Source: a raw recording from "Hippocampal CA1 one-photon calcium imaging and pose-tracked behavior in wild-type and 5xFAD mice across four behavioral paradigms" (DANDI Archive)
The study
The authors imaged dorsal CA1 in freely moving mice through a GRIN lens with a head-mounted miniscope, in three kinds of open field and a contextual fear task. In the plain open field and the fear task, wild-type and 5xFAD (Alzheimer's model) mice received saline or the NMDA-receptor blocker MK-801. The collection is for asking how CA1 cells represent place, movement, objects and context.

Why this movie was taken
It is one of 201 sessions, not chosen for what it shows. Wild-type male F54, 12 months old, explores a round 98 cm arena on day 3 of 3, one day after MK-801 (0.3 mg/kg i.p.); no injection today. Neurons express GCaMP6s (brighter when calcium rises). Left: fluorescence, fixed contrast. Right: local dF/F above each pixel's 30th percentile, diffuse background subtracted, black 0 to white +17.9%; field-wide changes show only on the left. The clip lasts 59.43 s (178 frames, about 0.33 s apart, each averaging 10), starting 318 s into the session; 2.53 µm per pixel. The mouse is by the wall throughout, mostly at 1-4 cm/s (about 9 cm/s at 10-12 s); the longest auto-scored rearing bout is 31.6-55.7 s. The video was motion-corrected by the authors; lossy compression leaves blocky texture, and brief events are blurred by averaging. No behaviour camera view is shown.

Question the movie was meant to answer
Which CA1 cells change their calcium signal, when and where in the field, as the mouse moves, pauses or rears?

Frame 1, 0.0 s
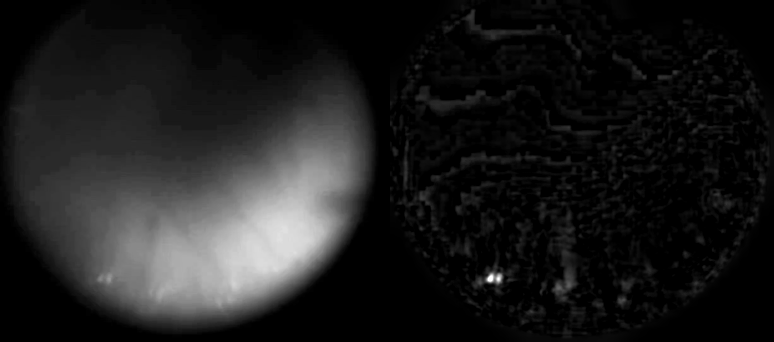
Dorsal CA1 is seen here through a GRIN lens about 1 mm across. Its pyramidal cells receive CA3 and entorhinal input on their dendrites, and when they fire, especially in bursts, calcium enters through voltage-gated channels and GCaMP6s brightens. The indicator decays over about a second or more, so each signal is a smoothed trace of recent spiking. In other work, many CA1 cells fire only in particular places, modulated by speed and behaviour, so few are expected to be active at once. The recording asks which cells join in as this wild-type mouse moves, pauses or rears by the wall, a day after MK-801.

Activity is sparse now. Two compact sources roughly 25 µm apart near the lens edge stand far above their baselines and show even in raw fluorescence, so they are probably neighbouring somata, already active when the clip starts. Fainter, blurred signal in the tissue to their right could be out-of-focus cells, dendrites or neuropil. Blood vessels cross the bright crescent of tissue as dark lines. The dim remainder yields no resolvable cells, only compression contours, so its silence cannot be read as inactivity. One frame cannot link these cells to place or behaviour.

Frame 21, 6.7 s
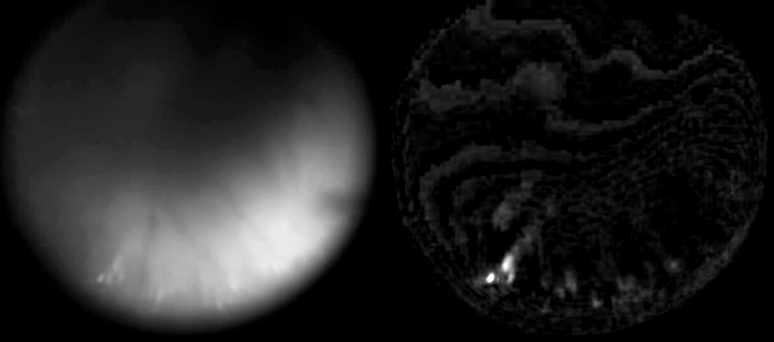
A handful of CA1 cells near the lens edge now take turns being active. The original pair fades by about 3.4 s, then only its outer member recovers. The two signals therefore separate, which supports two distinct cells rather than one blurred source.

By 3.4 s two more sources have brightened, one beside the pair and one further along the edge, each with a tail over 100 µm long. The farther one dims over the next two seconds, as expected of GCaMP6s after a burst ends. The nearer one fades too, then fires again by 6.7 s, stronger than before and visible in raw fluorescence. The tails could be apical dendrites filling with calcium. Both point toward the lens centre, however, so off-axis blur may contribute.

A diffuse patch farther in brightens around 2.4 s and again at 6.7 s, probably out-of-focus cells or neuropil. The mouse's slow movement along the wall may change place input, but these frames cannot test that.

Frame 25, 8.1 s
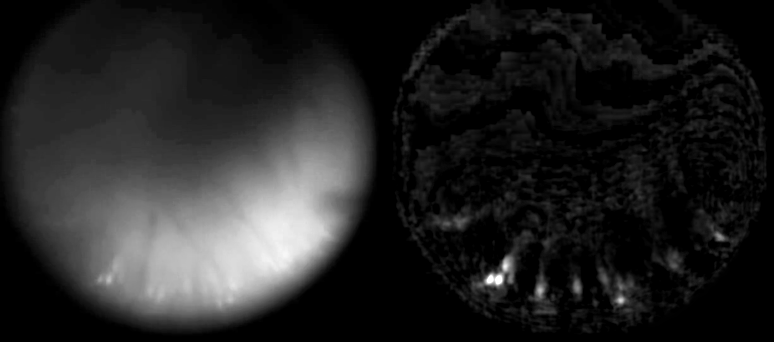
More CA1 cells join in within about one second, so activity spreads from one cluster to sources spanning over half a millimetre of the lens edge. One source far along the edge builds from 7.1 s, another between it and the pair appears at 7.7 s, and by 8.1 s a third lies between these two and one lights up on the far side. The pair's inner member jumps from near its low to as bright as its partner within one frame, a fast rise that suggests a new burst. Meanwhile the tailed cell beside it slowly dims, and the diffuse patch farther in fades.

Raw fluorescence across the bright tissue also climbs about 15% from 5 s, as the mouse's mean speed goes from about 1 to 3-4 cm/s. Staggered onsets and simultaneous declines show that individual cells change on top of this shared rise. Movement onset may raise excitatory input to many cells, but frame averaging hides spike timing, and blood-volume changes could add to the shared part.

The new tails also run inward. In another session from this mouse the same edge is a palisade of somata with roughly parallel inward processes, so apical dendrites in a layer seen partly side-on are the likelier reading, although off-axis blur may still contribute.

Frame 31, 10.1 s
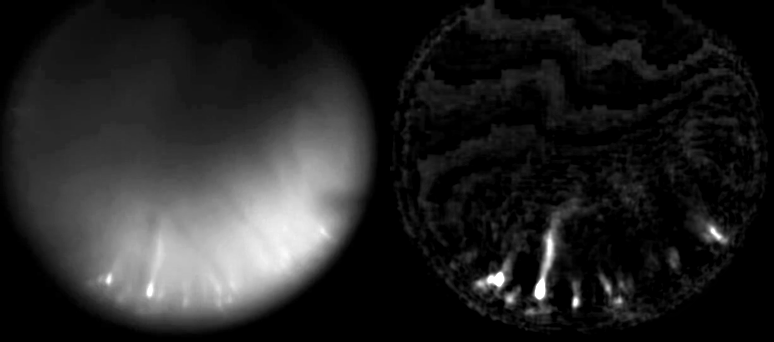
Two CA1 cells now carry the strongest signals, and one of them fills a long process. The source that appeared at 7.7 s brightens sharply at 8.4 s and stays high to 10.1 s, plainly visible in raw fluorescence; the pair's inner member becomes just as bright. Sustained signal beyond a single decay suggests repeated bursts in both, beginning as the mouse starts to speed up but before its fastest movement.

The first cell's process starts to brighten at 8.1 s and is near its peak by about 10 s. It runs some 170 µm inward before bending sideways, about 240 µm in all. That bend, and a dimmer neck between soma and shaft, fit an apical dendrite better than off-axis blur alone. Calcium there could come from back-propagating spikes or dendritic spikes; frame averaging cannot tell.

Elsewhere, cells change independently. The far-side cell peaks near 8.7 s, then partly dims. The pair's outer member weakens while the inner stays bright, and the tailed cell beside it fades. A neighbour about 55 µm from the inner member switches on near 9 s. At 9.4-9.7 s a compact source lights up about 35 µm outward of an earlier one, probably a separate neighbour.

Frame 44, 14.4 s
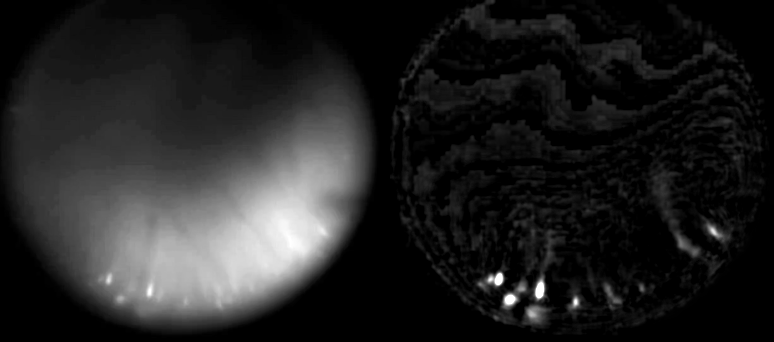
The CA1 cell with the long process is winding down, its dendrite ahead of its soma. Its bent apical process stays bright to 10.7 s, then dims stepwise and is nearly gone by 14.4 s, while its soma still saturates the dF/F display and is only slightly dimmer in raw fluorescence. Thin dendrites probably clear calcium faster, or spikes now invade them less; clipping may exaggerate the mismatch by hiding somatic decline.

A fainter cell about 60 µm from the pair brightens sharply by 11.4 s and stays high, suggesting repeated bursts. On the far side, the active cell weakens, then recovers at 13.8 s. Beside it, a curved process shows faintly around 12 s, fades, and returns by 14.4 s along some 230 µm, probably another dendrite driven by a new burst.

The fastest running, at 10-12 s, finds the bright tissue about 15% above its level in the first seconds, with many resolved cells on at once. This shared elevation fits stronger drive or neuropil activity during movement, although blood-volume changes could contribute. Individual cells still rise and fall within it, so turnover of place-related input could be added, but remains untested here.

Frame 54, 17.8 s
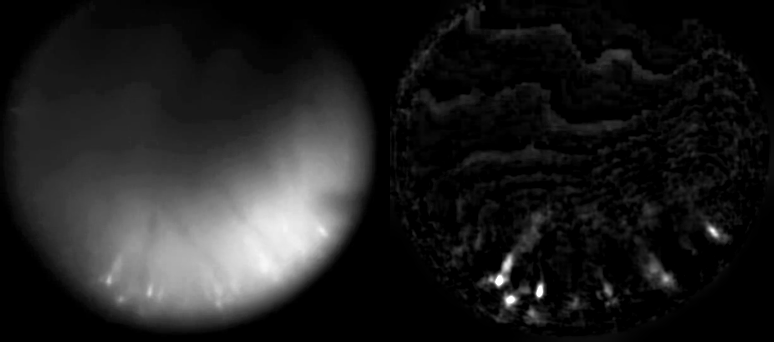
The tailed CA1 cell beside the pair fires again as most of the previous group declines. From 17.1 s its process lights up a third time, in the place where it was active at 3.4 and 6.7 s, extending roughly 230 µm by 17.8 s and visible in raw fluorescence. It meets the pair's inner member, so it could be that cell's apical dendrite. However, it brightened at 6.7 s while that soma was low, and dimmed at 8.1 s when the soma jumped, so it more probably belongs to a separate, overlapping cell. Clipping hides somatic dF/F changes, but raw fluorescence shows no matching somatic step now. Another broad, tilted source brightens toward the far side from 17.1 s, probably an out-of-focus cell and dendrite.

The cell with the bent process keeps shrinking on the dF/F display; its shaft lingers faintly until about 16 s, so calcium clears gradually there. A compact neighbour along the edge fades almost completely. The curved far-side process disappears by about 16.8 s and stays absent while the adjacent cell dims and then recovers, suggesting they belong to different neurons. Turnover continues during slow movement.

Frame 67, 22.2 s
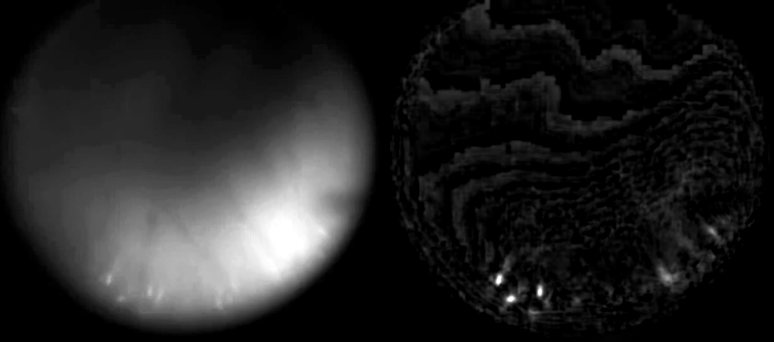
Dendritic signals now clear across the cluster, while most compact, soma-like signals persist. In the tailed process beside the pair's inner member, calcium leaves the far end by 18.5 s and retreats toward the base, with only a faint stub left by 22.2 s. A broad, club-shaped signal some 200 µm long appears by 18.5 s, inward of the edge cells; its shaft dims by 19.1 s, its base lasts until about 20.8 s. It is probably a deeper, out-of-focus cell and dendrite after a brief burst. Base-last clearance again suggests dendrites lose calcium sooner, though the thinner ends may simply fall below detection first.

Two short rearing bouts are scored at 18.9-19.5 and 19.9-20.7 s. A curved far-side process returns around 19-20.8 s while the neighbouring cell dims, supporting separate neurons. Its timing overlaps rearing, but it was also active earlier without it.

By 22.2 s, raw fluorescence rises broadly on the far side without comparably bright discrete cells. Summed neuropil or deep-cell activity could cause this, as could blood-volume or focus changes; background subtraction may hide part of it.

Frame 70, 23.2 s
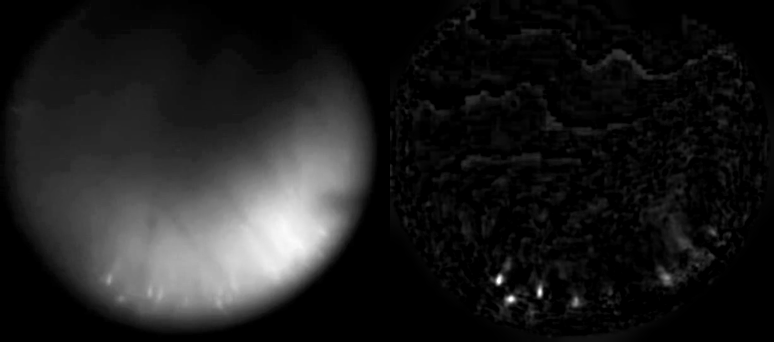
The broad rise in fluorescence reverses within about a second, while most discrete CA1 signals persist. Raw brightness falls mainly where baseline is highest, but compression contours also weaken across the dim tissue, so the earlier rise was probably more field-wide than my far-side description implied. The three brightest sources stay compact, which argues against a large focus shift. Summed neuropil activity declining at GCaMP-like speed would fit, as would changes in blood volume or illumination; these frames cannot separate them.

Against this falling background, one cell fires again. The compact source about 95 µm along the edge from the nearest bright soma, strongly active at 10-14 s, re-emerges at 22.5 s, strengthens by 22.8 s and persists to 23.2 s, probably reflecting a short burst. On the far side, the outermost source dims by about a third and its neighbour only slightly, while a diffuse streak remains, possibly out-of-focus dendrites. Individual cells therefore keep turning over independently of the shared signal, with no rearing bout or running to explain it.

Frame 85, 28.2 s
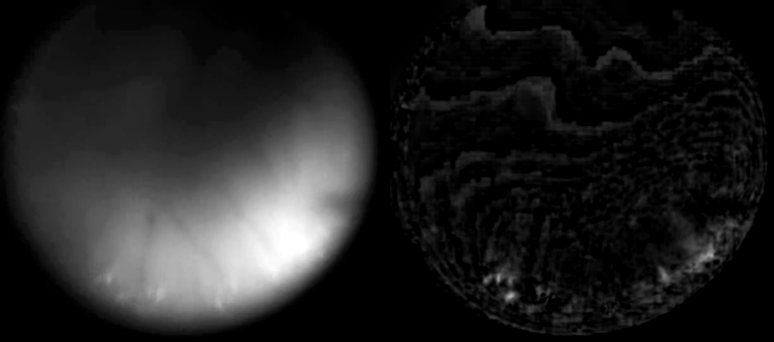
Activity shifts away from the edge cluster as its CA1 cells run down and a process on the far side becomes active. The far-side streak extends about 175 µm by 25.5 s, brightest at its outer end, and stays faint through 27.5 s. This strengthens the reading of an out-of-focus dendrite. By 28.2 s its base glows more strongly within a wider band along the lens edge, with little shaft signal: probably the same soma plus neighbours or neuropil. The adjacent compact source persists, fluctuating separately.

In the cluster, the two sources nearest the far side become faint by 28.2 s and the pair weakens, as expected when firing dwindles and GCaMP6s decays.

A rearing bout is scored from 26.7 s. At 27.2-27.5 s closely spaced new specks appear beside the pair, several neighbours drop together, and raw fluorescence rises broadly. Such abrupt joint changes suggest a slight local tissue or focus shift, possibly from the change in posture, so new firing there is uncertain. The slower run-down began well before the bout, so rearing cannot explain it.

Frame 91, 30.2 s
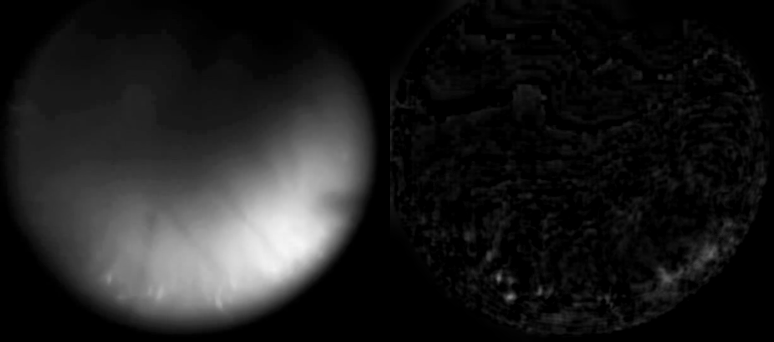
CA1 activity continues to run down through the end of a scored rearing bout (26.7-29.4 s), with no strong restart. On the far side, the broad band fluctuates and ends dimmer at 30.2 s. Its neighbouring compact source also weakens into a more diffuse glow, as expected if bursting becomes less frequent and calcium clears. The lack of a resolvable shaft still fits out-of-focus somata or neuropil.

Along the edge, the cell that earlier filled the bent process flickers slightly near 28.9 s and fades by 29.9 s. That could be a few spikes, though a slight shift of the tissue could look similar.

The pair's inner member and its neighbour about 55 µm away remain visible but keep dimming, while the outer member is almost gone. The nearby specks fade as the raw field darkens and contours in the dim tissue weaken. This favours the earlier suspicion of a brief focus or brightness shift over several new cells firing. A faint streak, roughly 100 µm long, appears inward of the pair and is clearest at 29.9 s, possibly a dendrite.

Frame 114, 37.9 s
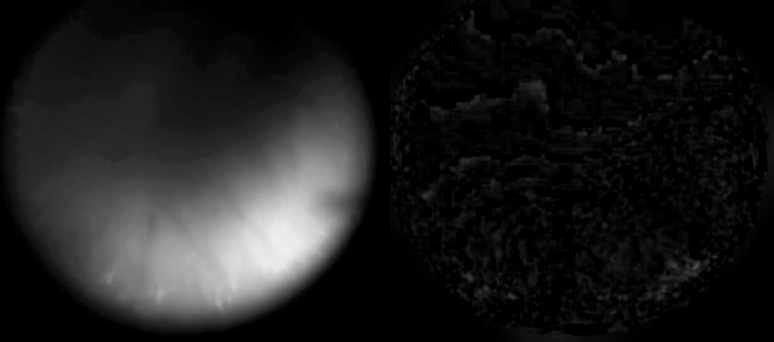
CA1 activity at the lens edge keeps running down into the long scored rearing bout (from 31.6 s), then gives way to a few brief signals in other cells. The neighbour about 55 µm from the pair's inner member is the clearest survivor at 31.6 s and fades slowly over the next seconds; the outer member is already near baseline. This decline began many seconds earlier, so this bout cannot explain it.

On the far side, one compact source lights up by 32.9 s and has mostly faded by 35.3 s, with another about 90 µm away peaking near 34.2 s. A further source, along the edge toward the cluster, was active at 7-12 s; it is faint at 32.9 s, peaks near 34.2 s with a weak process running inward, and fades by 36.6 s. That order fits a short burst with its dendrite briefly above detection. At 35.3 s two more appear, one beside the former pair and one farther around the opposite edge, both weaker or lost soon after.

Raw fluorescence also rises broadly near 34.2 s, so some diffuse far-side signal may be shared neuropil, blood-volume or focus change. By 37.9 s only a faint far-side band remains: this imaged group is largely quiet, though the bout continues.

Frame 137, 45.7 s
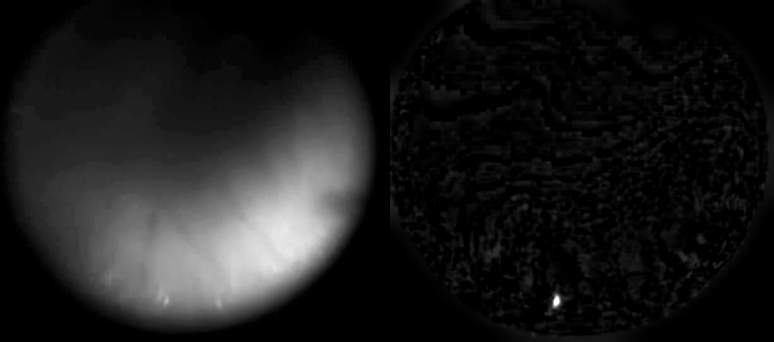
A CA1 cell that had shown no clear event switches on strongly while most resolved neighbours stay quiet. It lies about 50 µm along the edge from the cell that filled the bent process at 10 s and about 150 µm from the original pair, so it is a different neuron. It rises within about 0.7 s from 40.3 s and peaks near 41.6 s. It still clips the dF/F display near 45.7 s, but in raw fluorescence it has already lost about 40% of its peak. Brief events elsewhere halve in 1-2 s, so spiking probably continues after the initial burst at a dwindling rate. A statically bright cell about 20 µm away shows no comparable rise.

A faint streak runs about 120 µm inward from the soma at 40.6-41.6 s, then weakens while the soma persists. This fits dendritic calcium at burst onset, with later spikes invading the dendrite less, though blur may contribute.

On the far side, a compact source and a weaker neighbour about 60 µm away flash at 40.3-40.6 s and are nearly gone by 43 s. Another edge cell, about 90 µm away, flashes at 42.3-43.3 s. Raw fluorescence falls broadly meanwhile, so these are local events. All fall within the scored rearing bout, nearly 9 s after it began, so bout onset did not trigger them.

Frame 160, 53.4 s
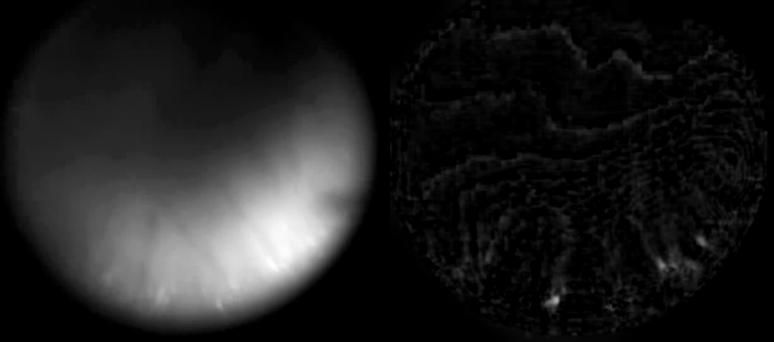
The CA1 cell that switched on at 40.3 s runs down slowly, while its neighbours give only brief signals. It stays near the top of the dF/F display for more than 11 s, but clipping hides a decline: its raw signal is about half its peak by 47 s and about 40% by 53 s. That is slower than the 1-2 s half-decay of brief events here, so some firing probably continued, with a small recovery near 49 s. If the mouse lingered in one spot, place-related input could sustain it; in other work CA1 place cells go on encoding location during immobility (PMC13400744). No position is shown here. No matching bright shaft accompanies the soma; a faint streak at 49.7 s lies about 40 µm beside it, perhaps another neuron's dendrite.

On the far side, a compact source brightens to a peak near 47.7 s with a faint inward process, then weakens by 49.7 s. A source in the same place is bright again at 53.4 s, joined by another about 115 µm away with inward streaks.

By 53.4 s the main cell's signal is dimmer and broader because a second lobe about 20 µm to its side has lit since 52.7 s. This may be an adjacent cell, although raw fluorescence also rises broadly, so a focus change could contribute.

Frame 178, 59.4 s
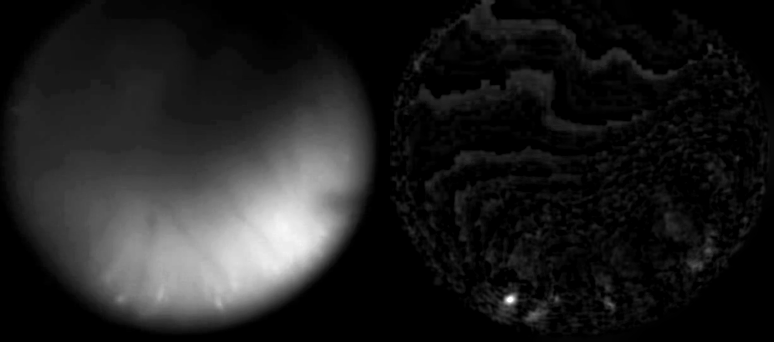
CA1 activity passes to different cells as the slowly fading cell falls silent. Its signal shrinks from 53.4 s to a faint spot by 56.4 s, as expected when firing ends and GCaMP6s decays. The lobe beside it also fades by 56.4 s, so no neighbour takes over there. The far-side sources fade within 1-2 s.

About 160 µm along the edge, one cell flashes at 54.4 s and fades. A second source some 25 µm from it then builds from 56 s to a peak at 57.4 s, so these are probably two cells. A process of over 100 µm lights with the second, then thins and dims by 59.4 s, consistent with brief dendritic calcium.

On the other side, a cell about 115 µm away jumps to display saturation between 57.4 and 58.4 s, is visible in raw fluorescence, and stays bright to the end, probably bursting. By position it is the neighbour of the original pair that was active from about 9 s and faded through 30 s. A weaker source between them builds from 55.4 s, peaks near 58.4 s and then dims.

The handover straddles the end of the long rearing bout (55.7 s), and the last cell begins to rise before the next is scored (58.4-59.4 s), so place, posture or ongoing turnover could explain it.

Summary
CA1 pyramidal cells integrate CA3 and entorhinal input on their dendrites. Firing, especially bursts, admits calcium, which GCaMP6s reports as a slow, smoothed signal. Here a small group of cells along the lens edge took turns being active; the dim centre resolved none.

Two neighbouring cells were active at 0 s. From 7 to 10 s, as the mouse began to move, activity spread along the edge and the whole bright tissue rose about 15%. Two cells became strongest, one with a bent process about 240 µm long, probably its apical dendrite, which cleared by about 16 s while the soma stayed active. Membership kept changing to 23.2 s, and activity ran down until the resolved group was nearly silent at 37.9 s. A different cell, about 150 µm from the original pair and without a clear event before, switched on at 40.3 s, peaked near 41.6 s and faded over some 15 s, amid brief signals elsewhere. A neighbour of the original pair, active from about 9 to 30 s, came back at 57.4-58.4 s and ended the movie bright.

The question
The movie answers this partly. It shows clearly which resolved sources change, when and where: the pair (0 s), many edge cells including one with a long process (10.1 s), several compact cells (23.2 s), almost none (37.9 s), one late cell (from 40.3 s), and a returning cell (59.4 s).

The link to behaviour is suggestive for movement and weak for rearing. Recruitment at 7-10 s coincided with mean speed rising from about 1 to 3-4 cm/s, and tissue brightness stayed high through the fastest movement (about 9 cm/s at 10-12 s). That is one running episode, and blood-volume or focus changes could contribute. Rearing was scored at 18.9-20.7, 26.7-29.4 and 30.4-31.0 s as well as 31.6-55.7 and 58.4-59.4 s. The run-down began before most of these, and the long bout contained both near silence and a strong onset nearly 9 s in. No position data and 0.33 s averaging leave place, speed and posture unseparated.

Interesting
1. A long process and the soma it meets do not share a time course. The process beside the pair's inner member lit near 3, 6.7 and 17.1 s, yet that soma was low at 6.7 s and jumped at 8.1 s as the process dimmed. It probably belongs to an overlapping cell; a dendritic event independent of the soma is the more interesting alternative. I am confident in the timing, not the identity. Another session from this mouse shows somata with parallel inward processes along this edge, which favours dendrites over lens blur. Two-photon imaging of sparsely labelled cells at several depths would test it.

2. A cell returns after silence. The neighbour of the pair that was bright at 23.2 s is absent at 37.9 s and bright again at 59.4 s. It could be re-entering a preferred place or context. Identity is fairly secure by position, meaning is a guess. Cell extraction across the full session, aligned with tracking, would test it.

3. A quiet cell switches on abruptly. It stayed flat for 40 s, rose within about 0.7 s, then took about 5 s to lose half its raw signal, against 1-2 s for brief events here. Continued, dwindling firing in its place field could explain this. Another guess is a plateau-driven burst: in other work, prolonged bursts triggered by dendritic calcium/NMDA plateaus can create place fields in previously silent cells, although not every large transient does (PMC12483510). One event in one clip cannot decide. Looking for the cell before and after this moment, with position, would test it.

